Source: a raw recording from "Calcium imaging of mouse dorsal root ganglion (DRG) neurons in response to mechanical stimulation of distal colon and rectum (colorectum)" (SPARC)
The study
The authors image dorsal root ganglia (DRGs) still connected to the mouse distal colon and rectum ex vivo, to characterise how colorectal sensory neurons respond to mechanical and chemical stimuli and where they lie in the ganglia.

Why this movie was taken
It is one of many recordings made across ganglia, mice and stimuli. This is the L2 DRG of a male mouse (17.2 weeks, saline group). VGLUT2 sensory neurons express GCaMP6f (brighter when calcium rises). The stimulus, read from the file name, is mucosal shear: fluid flow along the colorectal lining (20-30 ml/min in the record). Onset times are not recorded. Only a small share of a ganglion's neurons serve the colon. Top: widefield fluorescence, reduced in size. Bottom: the same field, aligned, showing each spot's rise over baseline relative to its surroundings (black none, white 4%), lightly smoothed; it hides field-wide changes, and focus shifts, movement or debris can light it up; rings or crescents are probably dust. 175 frames, 0 to about 35 s (timing inferred from this mouse's other recordings), one in 12 of 2100 kept, so brief events can be missed. Scale unknown. Not chosen for its content; may be uneventful.

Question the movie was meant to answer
Do any neurons in this ganglion change calcium during mucosal shear and, if so, which and when?

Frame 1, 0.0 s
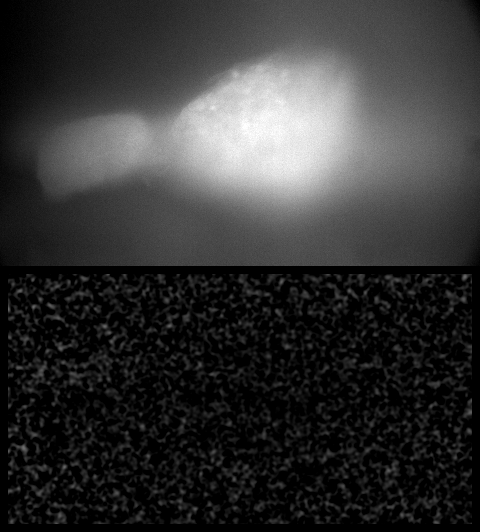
The L2 dorsal root ganglion holds the cell bodies of sensory neurons whose axons run out to the body and into the spinal cord. A few of them probably reach the colon, mostly through the lumbar splanchnic nerves. When flow drags on the mucosa, mechanically gated channels in afferent endings, such as Piezo2, may depolarise them, and epithelial cells could help by releasing serotonin or ATP. Spikes then travel to the ganglion and, on invading a soma, open voltage-gated calcium channels, so GCaMP6f brightens within a fraction of a second and fades over roughly a second or more. The experiment asks which VGLUT2 somata, if any, report the shear this way.

For now the ganglion looks quiet. Its broad glow sums resting fluorescence from many stacked neurons, and only along the edge nearest the paler, probably axon-filled nerve or root stump do single somata stand out. Those brighter cells may simply express more sensor, lie in better focus or hold higher resting calcium, so their brightness is not evidence of firing. The change map shows only fine grain, inside and outside the ganglion alike, with no soma-sized rise. Deep neurons could respond without being resolved through this haze.

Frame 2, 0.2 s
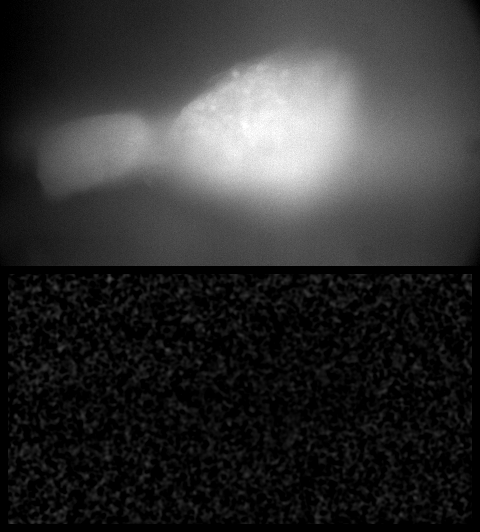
The ganglion stays quiet over this fifth of a second. No soma-sized rise appears among the resolvable neurons along its edge or in the hazier bulk, and the change map holds only fine grain, slightly weaker than before and no denser over the ganglion than over cell-free background, as expected of detector noise rather than calcium entry. A spike burst invading a soma in focus should raise GCaMP6f within this interval and leave a glow lasting several of the kept frames, so the visible neurons were probably not firing strongly just before or during it.

That fits resting sensory neurons, which in intact ganglia typically fire little without input from their endings. It does not show that they ignore shear: flow may not have started yet, few L2 cells are likely to serve the colon, and a single spike or a deep responder could be lost in the haze.

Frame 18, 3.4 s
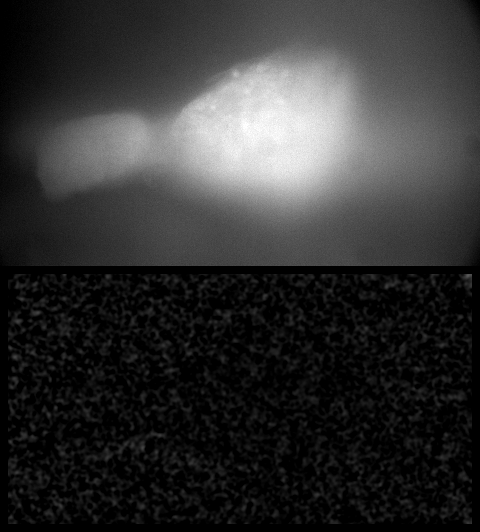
The ganglion's neurons show no calcium response over these three seconds: no resolvable soma along the edge, and no soma-sized patch in the hazier bulk, rises above the grain and stays up. A sustained train of spikes should have kept GCaMP6f raised across several of these frames, so continuous strong firing by a well-focused cell is unlikely, though a single spike could have come and gone unseen.

The only new feature appears at the end, a faint, thin streak along the lower margin of the nerve or root stump, near where it narrows toward the ganglion. It is long and edge-hugging rather than round, lies away from the visible somata, and was absent half a second earlier, so a slight shift of the tissue is a better explanation than calcium entry into axons. Fluid starting to move through the attached colon could tug on the nerve this way, but that is a guess; one faint streak cannot date the onset of shear.

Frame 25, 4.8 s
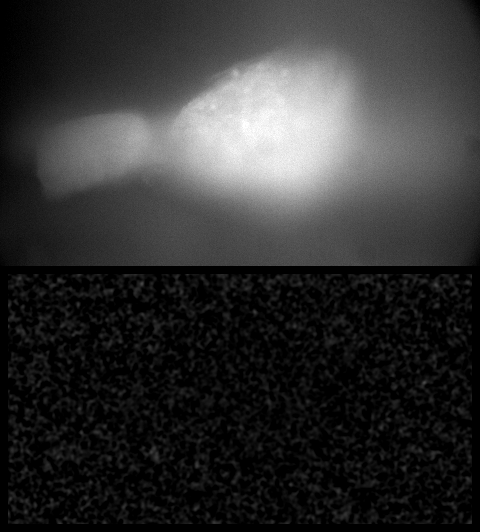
The ganglion's neurons still give no sign of responding: no resolvable soma along the edge and no patch in the hazier bulk rises and holds. The tissue that carries them moves instead. The nerve or root stump begins to rock at about 3.4 s, and at 4.6 s ganglion and stump step together, by much less than a soma's width, and stay in the new position. Fluid starting to move through the attached colon could tug on the nerve this way. Three other shear recordings in the dataset, one of them of an L2 ganglion from this mouse, show tissue starting to move at 4-5 s, and in two of these, from other mice, some neurons fire at about that time. Flow therefore probably began around 4.6 s here, but no stimulus record confirms it.

By the narrow neck, the earlier streak gathers into a small spot at 3.6 s and fades by 4.0 s, and a second weak spot appears from 4.4 s, a little further from the stump's margin, weakening by 4.8 s. A soma's calcium signal should return in the same place, so a spot that changes place while the tissue rocks better fits loose connective tissue being moved than axonal calcium.

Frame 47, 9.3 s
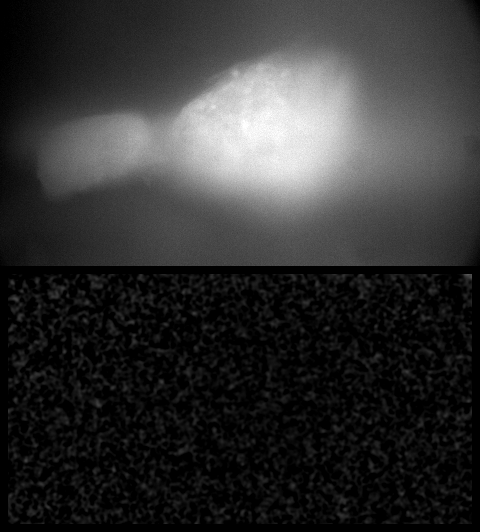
The ganglion's neurons remain quiet through these four and a half seconds. None of the resolvable somata along the edge, and no patch in the hazier bulk, rises above the grain and holds from one sampled moment to the next. The tissue keeps the position it took at 4.6 s, and the weak spot beside the neck lingers to about 5.4 s and then fades, as expected of loose tissue coming to rest. A faint speck over the nerve or root stump at 9.3 s is no stronger than the surrounding flicker, so it is not evidence of axonal calcium.

If the step at 4.6 s marks the start of flow, the visible cells have now been silent through more than four seconds of shear. That would not be surprising. In other mouse work, mucosal afferents, which answer light stroking, make up only about 4% of mechanosensitive fibres in the lumbar splanchnic pathway but about 25% in the pelvic nerve [PMC6288476], whose cell bodies lie in lumbosacral ganglia. L2 may therefore hold few or no shear-sensitive cells.

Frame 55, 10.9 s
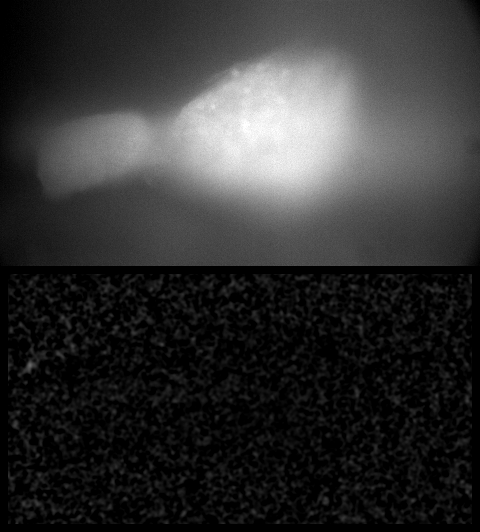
The ganglion's neurons remain quiet: no resolvable soma along the edge, and no patch in the deeper bulk, brightens above the grain and holds, so there is still no sign of a sensory cell firing strongly in response to shear.

The one change is again outside the ganglion. A faint patch appears at 10.7 s and strengthens by 10.9 s just beyond the far end of the nerve or root stump, with a weak trail running toward the ganglion alongside the stump's upper side. No somata are visible there, and axons carrying a volley should brighten within the stump rather than in the dim margin beside it. The ganglion and stump hold their position meanwhile, unlike at 4.6 s, so loose tissue or a particle drifting in the bath is more likely than either calcium entry or another tug on the nerve.

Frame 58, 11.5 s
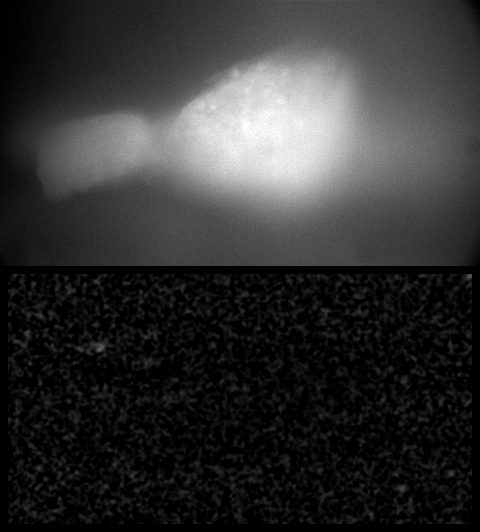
The ganglion's neurons still do not respond: none of the resolvable somata along the edge brightens, and no soma-sized rise holds in the deeper bulk.

The disturbance beside the nerve or root stump travels. From the stump's far end at 10.9 s, it becomes a short streak at 11.1 s and a compact spot by 11.5 s, having moved toward the ganglion in the dim margin clear of the stump's upper edge. It covers roughly two-thirds of the stump's length in 0.6 s, slowing after the first step. Even slow C-fibre spikes, at around half a metre per second, would probably cross a stump this small within milliseconds, and an axonal signal should stay within the tissue. A particle or loose strand drifting in the bath fits best. Such drift shows fluid moving around the ganglion, not necessarily flow through the colon, so it says nothing about the shear.

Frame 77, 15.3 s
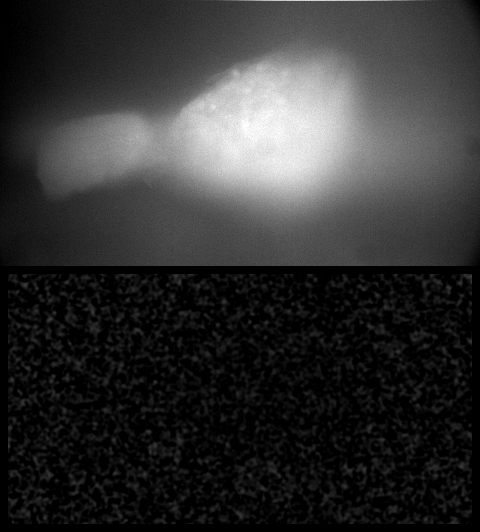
The ganglion's neurons remain quiet: no soma along the edge or in the deeper bulk shows a rise that holds above the grain through 15.3 s, so there is still no evidence of strong firing to shear.

The object seen beside the stump drifts on across the ganglion. At 11.7-11.9 s it is a bright streak along the neck's upper margin. From 12.1 s it becomes a dim patch over the edge where single somata are visible, and by 12.5 s this has crossed to the ganglion's far shoulder; it is gone by 12.7 s. A particle that scatters light would look bright over dim surroundings but shade the glowing ganglion behind it. A fall in calcium is a poor alternative, since resting GCaMP6f leaves little room to dim and successive groups of neurons would have to fall and recover in turn. The edge neurons return to baseline, so its passage leaves no sign of having excited them.

At 14.9 s a small spot brightens beside the tissue tag below the neck, at the place that brightened at 4.4 s, and fades by 15.3 s. It lies outside the ganglion, on the edge of the tag, so a moving strand is likelier than a soma firing.

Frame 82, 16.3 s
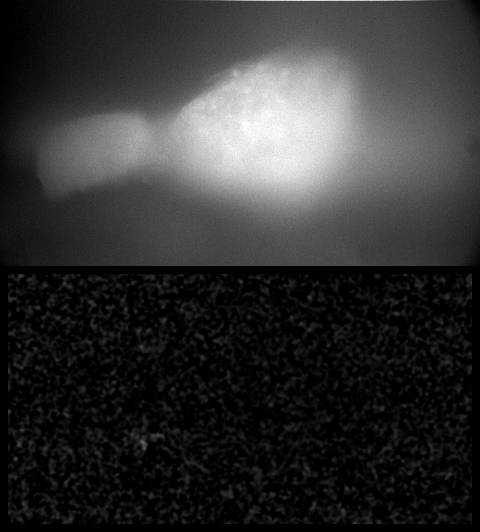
The ganglion's neurons still show no response: no edge soma and no soma-sized patch in the deeper bulk rises and holds, so nothing here suggests strong firing to shear.

The tissue at the narrow neck changes instead. By 16.1 s a small, branched patch brightens at the neck's lower margin, beside the corner of the nerve or root stump, and it persists at 16.3 s with a thin arm toward the ganglion. This is the place that brightened at 3.6 s. The neighbouring place on the other side of the tissue tag, bright at 14.9 s, is now dark, just as the two took turns at 3.6 and 4.4 s. Alternation between neighbouring points is what a tethered strand of connective tissue or sheath would produce by swinging to and fro. Calcium in axons should follow the nerve's interior rather than switch between two sides of a marginal tag, though a frayed axon bundle cannot be wholly excluded.

A fainter bar above the neck appears at the same time, which suits local movement.

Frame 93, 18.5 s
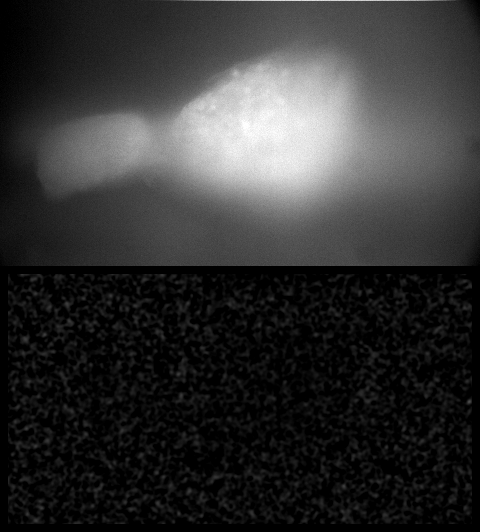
The ganglion's neurons stay quiet: no soma along the edge and no soma-sized patch in the deeper bulk rises above the grain and holds through 18.5 s. More than half of the recording has now passed without a sign of sustained firing in a well-focused cell, although brief spikes, or responders deep in the haze, could be missed.

The branched patch at the neck's lower margin is gone by 16.7 s and does not return here. A loss within 0.4 s fits a strand swinging back better than the slower fade expected after a strong calcium load, though a small, brief axonal signal could also vanish that fast. The neck is calm again and no soma has been activated around the disturbance, so nothing links it to sensory input from the colon. If flow began with the tissue step at 4.6 s, the visible cells have been silent for about 14 s of it.

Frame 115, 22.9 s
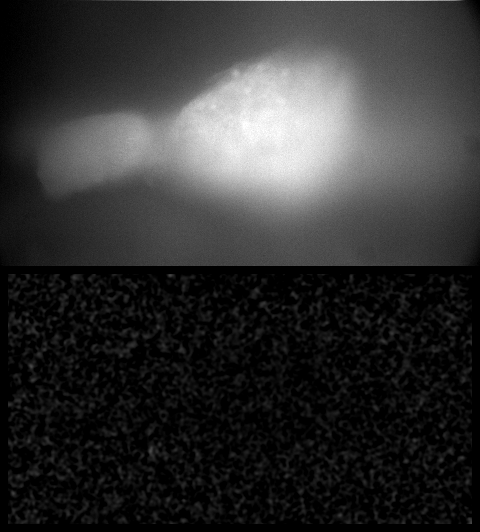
The ganglion's neurons remain quiet for another four and a half seconds. No soma along the edge and no soma-sized patch in the deeper bulk rises above the grain and holds through 22.9 s, so no well-focused cell shows the lasting GCaMP6f rise that a sustained train of spikes should produce.

The tissue tag below the neck stirs again. A small spot brightens at its edge at about 19.5 s and again at 22.7-22.9 s, each time at the place seen at 4.4 and 14.9 s and each time briefly. Return to one place is what a firing cell would do, but this place is outside the ganglion and takes turns with its neighbour across the tag, so a loose strand moving to and fro remains likelier than axonal calcium.

About two-thirds of the recording has now passed. If flow began with the tissue step at 4.6 s, some 18 s of shear have drawn no visible response, which would favour few or no strongly responding colonic neurons among the visible cells.

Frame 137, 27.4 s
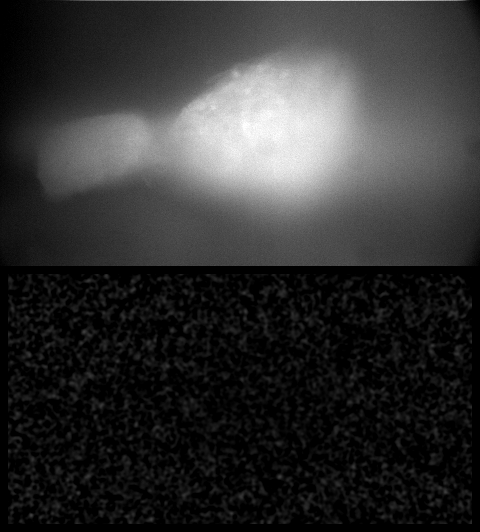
The ganglion's neurons give no sign of responding through 27.4 s: no soma along the edge, and no soma-sized patch in the deeper bulk, rises above the grain and holds, so strong, sustained firing in a well-focused cell remains unlikely.

The tissue itself moves again. At 25.1 s the nerve or root stump rocks for about half a second while the ganglion stays nearly still, so a band along the stump's upper edge dims as faint patches brighten lower down; calcium entering its axons should brighten the interior without dimming one edge. The strand below the neck stirs once more at 26.4-26.8 s. From about 26.5 s ganglion and stump begin moving together, opposite to the step at 4.6 s, and by 27.4 s they have covered most of that distance. A pull that is released would do this, so flow probably stops at about 26.5 s. Other shear recordings of the dataset show a similar second movement at 26-27 s. If so, the visible somata stayed at baseline through roughly 22 s of shear.

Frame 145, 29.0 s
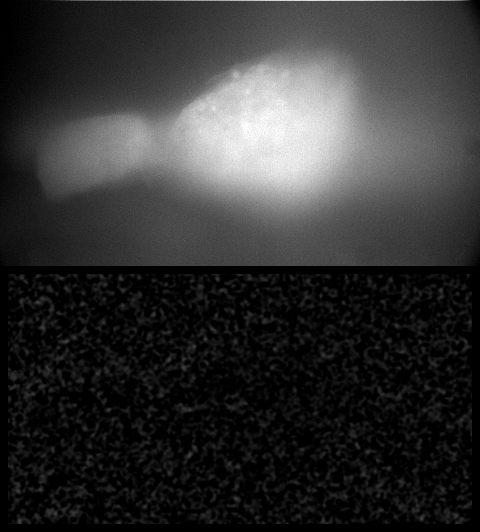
The ganglion's neurons show no calcium response through 29.0 s. The resolvable edge somata stay at baseline, and the deeper bulk holds no rounded rise that outlasts the flicker.

The preparation is still relaxing. Ganglion and stump go on moving in the direction they took at about 26.5 s and by 29.0 s have nearly come to rest, a little beyond where they lay before the step at 4.6 s. That is what tissue would do after a pull on the nerve ends, and it supports flow having stopped, though nothing in the record confirms it.

A faint speck appears at 28.2 s inside the ganglion's neck-facing end and becomes a short, weak arc by 29.0 s, with a fainter partner deeper in the ganglion. These arcs are rims of dust on the optics, exposed as the tissue moves beneath it, since another recording of this mouse, with different tissue in view, shows the same arcs at the same places. They do not report calcium.

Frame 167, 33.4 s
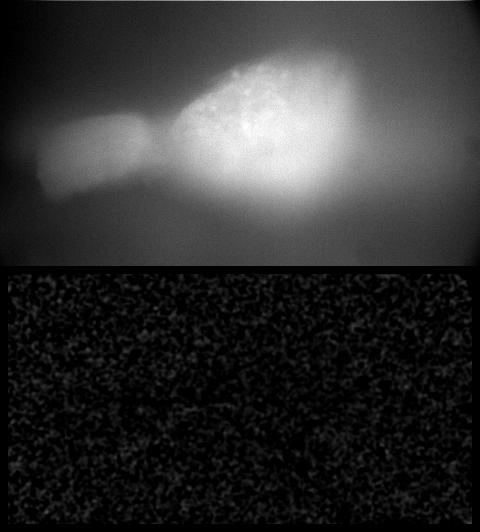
The visible neurons still give no calcium response through 33.4 s: the edge somata stay at baseline, and no soma-sized rise builds and holds in the deeper bulk.

The ganglion and stump now lie nearly still in their displaced position, and the faint signals that persist are consequences of that shift. The arc inside the ganglion's neck-facing end holds its place for about five seconds without the rise and decay of a firing soma, as a dust rim over shifted tissue should. A weak band in the dim margin above the stump and neck also persists through 33.4 s; it follows the tissue's outline and contains no visible somata, so a displaced edge explains it better than calcium.

If flow ran from about 4.6 to 26.5 s, these seconds after it also show no late firing in a focused cell. In two ganglia from other mice in this dataset, some neurons do brighten at or after 27 s in shear recordings, so the end of flow was worth watching too. No neuron here can be called a shear responder.

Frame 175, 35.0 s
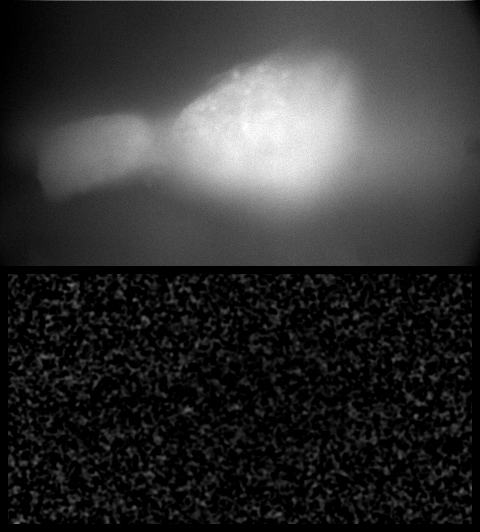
The ganglion's neurons end the recording as they began, without a clear calcium response: through 35.0 s no edge soma brightens and no rounded rise builds in the deeper bulk. The slightly stronger grain at 35.0 s covers cell-free areas too, so it is noise, and the ganglion's overall fluorescence does not rise; it drifts down by under 1%, as the background does, so there is no widespread calcium entry either.

The arc at the ganglion's neck-facing end, a small speck at 35.0 s, is still the dust rim and not a cell. A diffuse patch below the neck, near the tissue tag, flickers until 34.4 s and is weak by 34.8 s; it is too faint to count as an event and lies where the loose strand moved before.

This movie therefore identifies no shear responder among the visible neurons. That would suit sparse colonic innervation from L2. Mucosal afferents are usually silent at rest and answer stroking with only a brief burst [PMC6288476], so short responses between sampled moments, and deep responders, remain possible.

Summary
Colorectal sensory neurons keep their somata in the dorsal root ganglia. When shear opens mechanically gated channels in their endings, spikes should travel to the ganglion, admit calcium into the somata and brighten GCaMP6f within a fraction of a second, with a decay over roughly a second or more.

In this L2 ganglion, the visible VGLUT2 neurons stayed at baseline from 0 to 35.0 s. No edge soma, and no soma-sized patch in the hazier bulk, showed a distinct rise and decay.

The tissue moved, however. Ganglion and stump stepped together at 4.6 s, held their position, and moved back the other way from about 26.5 s. Three of the four other shear recordings compared move at similar times, so flow probably ran from about 4.6 to 26.5 s. The other changes also suit movement. A loose strand below the neck swung to and fro (3.6-5.4, 14.9-16.3, 19.5, 22.7-22.9 and 26.4-26.8 s), a particle drifted along the stump and across the ganglion (10.7-12.5 s), and the stump rocked at 25.1 s. The faint arcs inside the ganglion after 28 s are dust rims over shifted tissue.

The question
The movie answers the question partly. No visible neuron detectably changed calcium, so there is no responder to name or time. Apart from the dust arcs, no soma-sized rise in the ganglion exceeded about 0.6% in the change map. The same measure found a soma rising about 1.3% in another recording of an L2 ganglion from this mouse, and clear responders in three other ganglia. Overall ganglion fluorescence did not rise either. If flow began at 4.6 s, the visible cells were silent through about 22 s of shear. The movie cannot show that L2 neurons ignore shear: the flow times are inferred from movement, brief transients of 1-2% would be missed, deep cells are blurred, and no visible soma is known to serve the colon.

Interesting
1. The tissue's step at 4.6 s and return from 26.5 s may record the stimulus itself, as a tug transmitted along the attached nerve. Confidence in the movement is high, in flow as its cause moderate: the T12 recording shows no such steps. A logged pump signal would test it. Such a tug could also excite afferents directly, so a control that moves the tissue without flow is needed.

2. The edge somata differ in resting brightness, and those differences persist from 0.0 to 35.0 s. The pattern is clear, but its cause is not: sensor expression, focus or resting calcium could each explain it. Sectioned imaging with a ratiometric indicator or a co-expressed reference protein, followed by subtype staining, would test this.

3. The visible neurons showed no obvious ongoing firing, and a recording of this same field during probable distension shows no soma response either. They may simply not serve the colon; lost viability or conduction is the alternative. In the other L2 recording from this mouse one soma did brighten for many seconds, so at least some of its neurons could signal, but that rise began about 2 s before the tissue stepped and is not clearly shear-evoked. Electrical stimulation of the nerve or high potassium afterwards would check responsiveness, and retrograde tracing from the colon would show which cells matter.

